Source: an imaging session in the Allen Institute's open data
# When the grating fails to come: pause cells and a resting rebound in mouse visual cortex

For 27 minutes a mouse watched the same striped pattern flash on and off, and its visual cortex was most strongly stirred when the pattern stayed away. Whenever the gray interval stretched to a second, about one neuron in five climbed steadily in activity until the stripes returned. Averaged over all cells, the end of that empty second produced about half again as much signal as the stripes did.

The same cortex also seemed to anticipate the rhythm. While the mouse rested, its neurons surged together just before each flash. That surge behaved like a rebound from the previous flash, and it vanished when the mouse ran. Running also split the cortex by depth, quieting the shallowest neurons and lifting the deepest. The grating stayed the same throughout, but which cells were active, and when, depended on the recent past and on the animal's state.

## The circuit and the experiment

Primary visual cortex (V1) receives the eye's signals through the thalamus, mainly in layer 4. Layers 2 and 3 above it pass signals to other cortical areas, including the neighboring lateromedial area (LM). Layer 5 below it also projects out of the cortex. One theory holds that these circuits learn what will happen next and signal departures from it. Another holds that adaptation and recovery are enough to make them look as if they do.

This session, from the Allen Institute's OpenScope program, followed 2,176 neurons for 73 minutes in one three-month-old male mouse. There were 1,314 in V1 and 862 in LM, at four depths in each area, from about 65 to 400 µm. That spans roughly the top of layer 2 to upper layer 5. The calcium indicator, jGCaMP8s, was concentrated in cell bodies and expressed without distinction between excitatory and inhibitory neurons. Activity is given as ΔF/F, the rise in a cell's fluorescence over its baseline, sampled about every 0.1 s. Tuned cells began to respond 60 to 80 ms after their preferred stimulus appeared.

The mouse had no task and could run on a wheel. In the main block, one drifting grating appeared 2,239 times, for 0.37 s each, separated by 0.33 s of gray. Occasionally the gray lasted 0.13 s, 0.48 s or about a second, the last because a grating was delayed or omitted. The mouse rested for 59% of this block and ran for 37%. Six-minute blocks with the same rhythm and occasional omissions, but mixed directions, came before and after. Later came gratings shown back to back, the original grating at irregular intervals, a continuously visible grating, an abstract movie and small patches for mapping receptive fields.

## A fifth of the neurons climb during a long pause

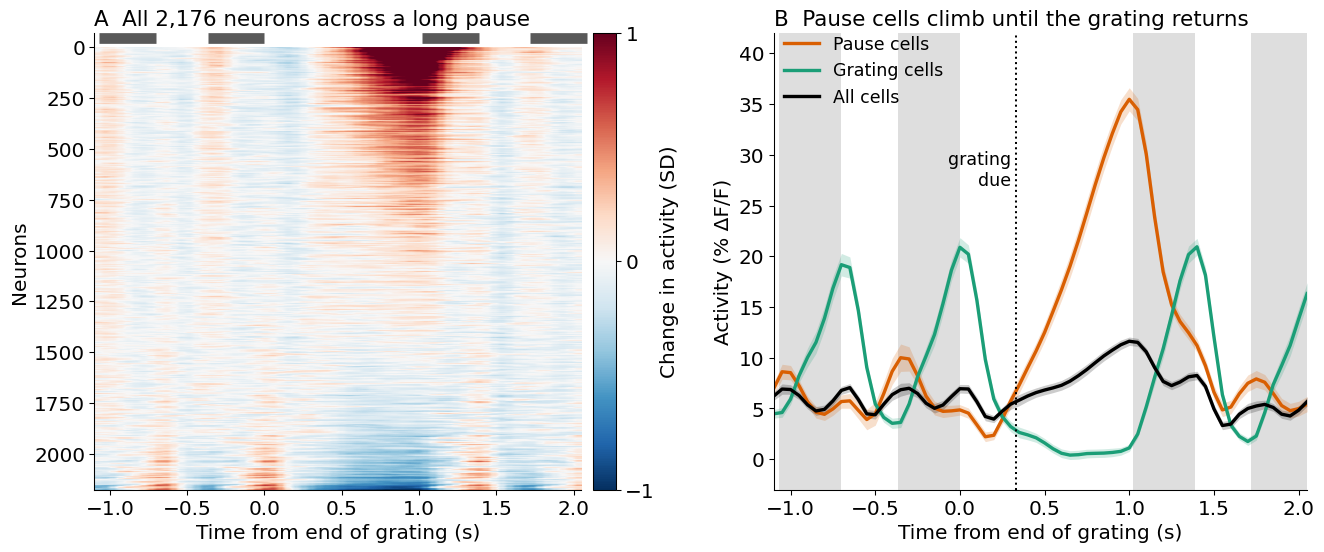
*Activity around a long pause. Bars in A and shading in B mark gratings. Cells in A are ordered by their activity in a separate set of pauses.*

During the long pauses, 477 neurons (22%) rose above anything they reached in the average ordinary cycle. Call them pause cells. At most one cell behaved this way at arbitrary moments in the rhythm. Their activity began to rise about 0.2 s after the last grating ended and was still rising when the next one cut it off. Late in the pause they averaged 30% ΔF/F, against 5% over an ordinary cycle, measured on pauses that played no part in identifying them. The climb appeared in 65 of 68 pauses.

The cells that followed the grating fell to baseline meanwhile, but the pause cells more than made up for them. The whole population averaged 10.1% ΔF/F late in a pause and 6.6% late in its response to a grating. The margin was twofold at rest but only about a quarter during running, when the grating response was stronger.

Pause cells made up 24% of V1 and 19% of LM. They were most common near 300 µm, around layer 4, where they reached 31% in V1 and 26% in LM. At the shallowest depth they were 15%. They were otherwise ordinary visual neurons: 89% distinguished among grating directions and 98% responded repeatably to the movie.

A startle does not explain the climb. Neither pupil size nor running speed changed measurably after a pause, and the climb was the same size at rest and during running (29% and 31% ΔF/F). The signal belonged to the cells, whose fluorescence rose seven times as much as that of the tissue around them.

An afterimage or a motion aftereffect is also unlikely, because these should favor cells tuned to the repeated grating's orientation or to the opposite motion. Only 13% of cells preferring the repeated direction were pause cells, and 18% of those preferring its opposite, against 25% of cells preferring other directions. The likeliest mechanism is that a full-screen grating holds down many cells that it does not drive, and that these cells escape over about a second. Inhibition itself was not measured.

In other work, ramps during omitted images were prominent in inhibitory VIP cells, while most excitatory cells in layers 2 and 3 showed little (Garrett et al., 2020, eLife). VIP cells are far too rare to make up a fifth of cortex. Most of the pause cells here are therefore probably excitatory.

## The climb is steepest when one grating repeats steadily

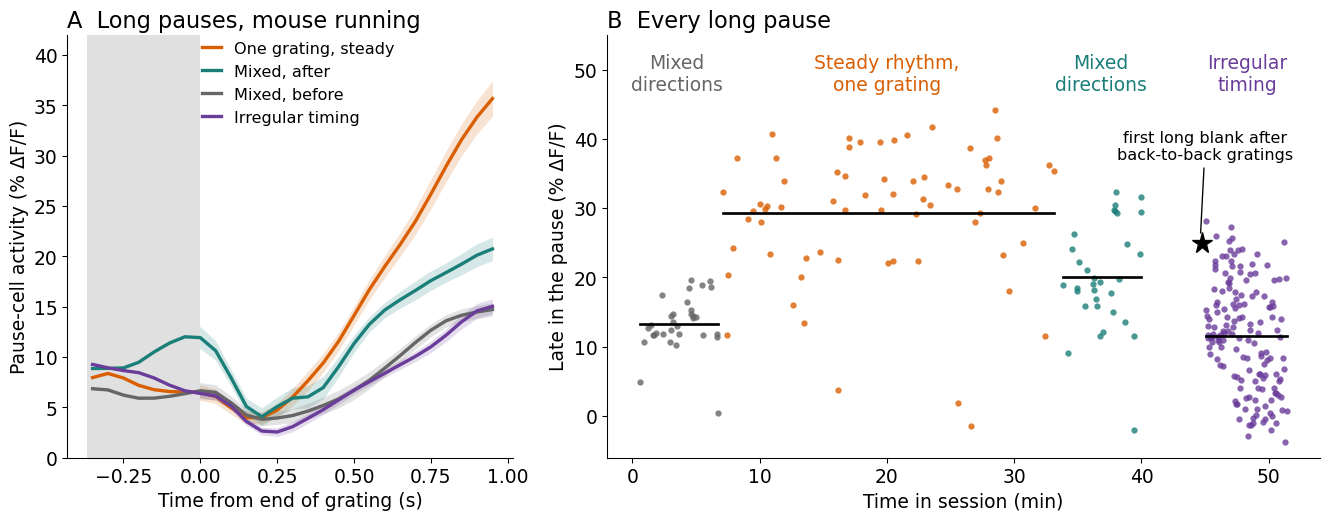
*A: long pauses during running in four blocks, with the last grating shaded. B: each dot is one pause, at rest or running, and black lines are block averages.*

Long pauses made up 3% of intervals in the steady rhythm and 48% in the irregular block, which used the same grating. With the mouse running and its pupil of nearly the same size, pause cells reached 31% ΔF/F in the steady rhythm (24 pauses) and 13% under irregular timing (34 pauses, all in that block's first two minutes). The difference held for the entire population, at 10.4% against 6.5%. Even cells singled out for their activity in the irregular block were more active in the steady one.

At rest the comparison was less clean, because the pupil narrowed and the eye drifted further sideways during the irregular block. With pupil and gaze roughly matched, pause cells still differed, at 30% against 17% ΔF/F, but the population as a whole no longer did so reliably.

Rarity alone did not set the size of the climb. Long pauses were also rare in the two mixed blocks, at 6% of intervals, yet during running the pause cells reached only 14% and 19% ΔF/F there. Faster running in those blocks did not explain the gap. Partly different cells climbed, but the whole population also reached only 7.1% and 8.0%.

A larger response to a more surprising event is what a prediction error should look like. The climb started too soon to be a precisely timed one, however. In the running mouse it was already under way 0.3 s after a grating in the steady rhythm, but not under irregular timing. The next grating was not yet due, so nothing had gone wrong.

Nor did it seem to need that rhythm. The first long blank after five minutes of back-to-back gratings, broken only by occasional quarter-second gaps, drove the pause cells to 25% ΔF/F. This was a single event, and a grating was due then too.

Long practice added little, since the main block's four quarters averaged 29%, 29%, 29% and 32% ΔF/F. A faster change remains possible. That block's first long pause, 22 seconds in, evoked 32%, but the next three evoked 12%, 20% and 24%. The mouse had also already seen six minutes of the rhythm in the opening block, over which the climb grew from about 10% to 17%.

My guess is that the climb reflects adaptation to the last several seconds or more of vision. Gratings filled 51% of the time in the steady rhythm and only 30% in the irregular block, and denser stimulation could wear down inhibition and leave a stronger release. The mixed blocks were just as dense, at 49%, so repeating one pattern would have to matter too. The fit is imperfect: within the irregular block, recent exposure predicted the climb only weakly (correlation about 0.18). This session cannot separate slow adaptation from a broad expectation that the same grating will return.

Huang et al. (2026, Science Advances) also attributed ramps in mouse visual and parietal cortex to recovery from the last stimulus. They found nearly identical responses under regular and irregular timing, unlike the cells here. Their two contexts had the same average interval, whereas these did not, which may explain the disagreement.

## Mistimed gratings evoke no clear error signal, and repeated ones do not fade

When a grating came 0.2 s early, the 371 cells driven by the grating were still active from the previous one and ran about a fifth higher than usual. About 120 neurons differed from normal in the first 0.2 s, probably through such carry-over, but only one or two did in the rest of the response. When a grating came 0.15 s late, almost no cell responded differently. With about 35 trials each, small effects could have been missed.

After a full second of gray, the grating cells responded about 10% more strongly, as modest recovery from adaptation would predict. Across the population, 255 cells were more active during that delayed grating, but 207 of them were pause cells, probably still winding down. The circuit registered a long blank far more clearly than a small error in timing.

The grating cells also failed to habituate. From the first to the last third of the block, their response grew from 17% to 23% ΔF/F during running and from 7% to 13% at rest. This was probably not learning about that grating. Between the two mixed blocks, responses to its direction grew by 37%, and responses to the other directions by 10% to 49%. A slow change in arousal, focus or the indicator's signal is the simpler explanation.

## At rest, a rebound imitates anticipation

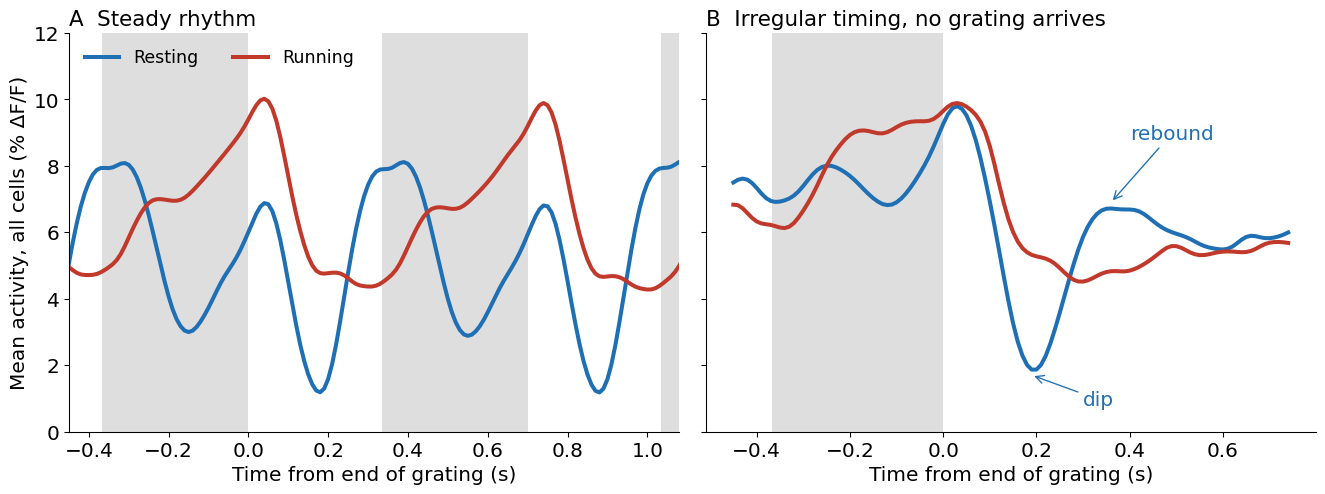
*Average activity of all neurons. Shading marks gratings. In B the screen stays gray throughout the time shown after the grating.*

In the running mouse, the population rose during each grating and fell during each gray interval. In the resting mouse it beat twice per cycle. Activity collapsed to about 1% ΔF/F at 0.18 s after the grating ended, then surged to nearly 8% by 0.33 s, just as the next grating appeared. A second dip followed about 0.2 s into that grating.

Among cells locked to the rhythm, 60% peaked within about 50 ms of grating onset at rest, too early to be responding to it. During running only 16% did.

The surge was timed from the previous grating. Under irregular timing, the same dip and rebound appeared at nearly the same delays, even when no grating came. The rise from dip to rebound was 4.8 points of ΔF/F in the steady rhythm and a somewhat smaller 3.0 under irregular timing. It was already 4.3 in the opening block. During running there was no rise in the population average. The experiment's 0.33 s interval apparently matched the circuit's own recovery time.

The rebound was a collective event. It reached half height at 0.24 to 0.27 s at every depth in both areas, and its size varied together in V1 and LM from trial to trial (correlation 0.78). It was detectable in 80% of cells, or 58% after a deliberately excessive allowance for background fluorescence. Large calcium events were more than three times as frequent in the rebound as in the dip.

Awake mice are known to have a 3 to 5 Hz oscillation in visual cortex that visual stimuli can trigger (Einstein et al., 2017, Journal of Neuroscience). It depends on waking state and involves the thalamus (Nestvogel and McCormick, 2022, Neuron). The dip and rebound may be one cycle of that oscillation, set off at each edge of the stimulus. Shared thalamic drive would explain why two areas move together, as would their direct connections, but the thalamus was not recorded.

## Running quiets the top of the cortex and lifts the deep cells

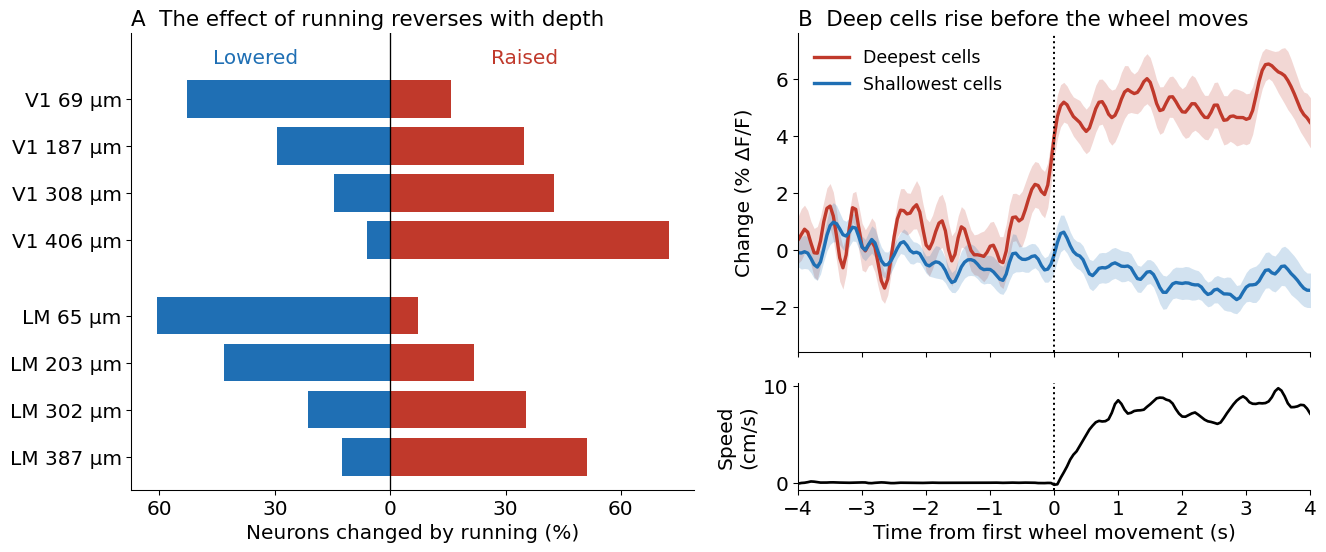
*A: neurons whose average activity changed with running during the main block. B: the average of 17 starts from rest.*

Running is generally found to strengthen visual responses in mouse V1 (Niell and Stryker, 2010, Neuron), and here it nearly doubled those of the grating cells. Its effect on average activity, however, reversed with depth, in the same orderly steps in both areas. Of the 320 shallowest neurons, 56% were lowered and 13% raised. Of the 460 deepest, 64% were raised and 9% lowered. Chance would give about 1% in all. The deep population rose in all ten running bouts examined, and the shallow one fell in nine. The gradient persisted among cells with similar event rates.

The shallow cells lost 59% of their large calcium events during running. Much of what they lost was the rebound. At that moment in the cycle they fell from about 5% to 1% ΔF/F, whereas their responses to their preferred gratings hardly changed. Consistent with this, running did not lower them during the movie, when the fast population fluctuations of rest were absent, though the mouse rested only briefly then.

The deep cells changed in a different way. Their fluorescence rose to a sustained level about 4 points higher, while its fluctuations stayed the same size. Their large events became a fifth more frequent when measured from a fixed baseline and a third less frequent when measured from the raised level, so whether they burst less is unclear. Across the whole population, fast fluctuations became less shared: the average correlation between two cells fell from 0.037 to 0.011. A plausible reading is that deep cells gain steady, less synchronized firing. Acetylcholine and noradrenaline, which are known to alter cortical responses during locomotion, are candidate causes.

## Deep cells change before the mouse moves

The deep cells began to rise about half a second before the first detectable movement of the wheel. Between 0.7 and 0.1 s before it, they had gained 1.6 points of ΔF/F, about a third of their eventual 5.1. This happened in 13 of 17 starts and was rarely matched by random moments of rest (p = 0.003). The remainder came abruptly as the wheel started. The shallow cells gave no such warning, and nearly all of the pupil's dilation came after the wheel moved. When the mouse stopped, the deep signal took several seconds to subside.

A shift of the brain under the microscope can mimic a sustained change in fluorescence. A signal that leads the movement and outlasts it is harder to explain that way, although postural adjustments could have gone undetected, and in about a third of starts the eye jumped just before the wheel turned. My guess is that the deep cells register a brain-wide change of state that prepares for running. Nothing here implies that visual cortex initiates the movement.

## Few cells are unresponsive, but large events are rare

Almost every detected neuron responded to something. In all, 86% were tuned to the orientation or direction of gratings, about 95% responded repeatably to the movie and 59% were sensitive to the position of a small patch. Only 45 cells (2%) did none of these things, and only 9 also ignored the rhythm and its pauses.

Of those 45, 42 lay at the shallowest depth. They were dim and produced a tenth as many large events as other cells, so some may have had responses too weak to see. Grating tuning was found in 56% of the shallowest cells and 92% of the rest, in line with the increase in responsiveness with depth reported by O'Herron et al. (2020, eNeuro). Completely silent neurons may never have been detected, so these fractions are probably overestimates.

Strong activity was nevertheless sparse. The median cell produced 3.2 large calcium events per minute, meaning peaks that rose five times its noise above its recent level. A typical event nearly doubled the cell's fluorescence and was mostly over within 0.2 s, and probably reflected a burst of spikes. The most active tenth of cells produced 32% of these events.

A single grating drew a large event from only 2.5% of neurons, and an equal stretch at the end of a long pause from 5.3%. Even a pause cell produced one in only about 15% of pauses, although without one it still averaged three times its usual activity. The dependable climb therefore belongs to the group, with a shifting minority responding strongly each time the grating fails to come.

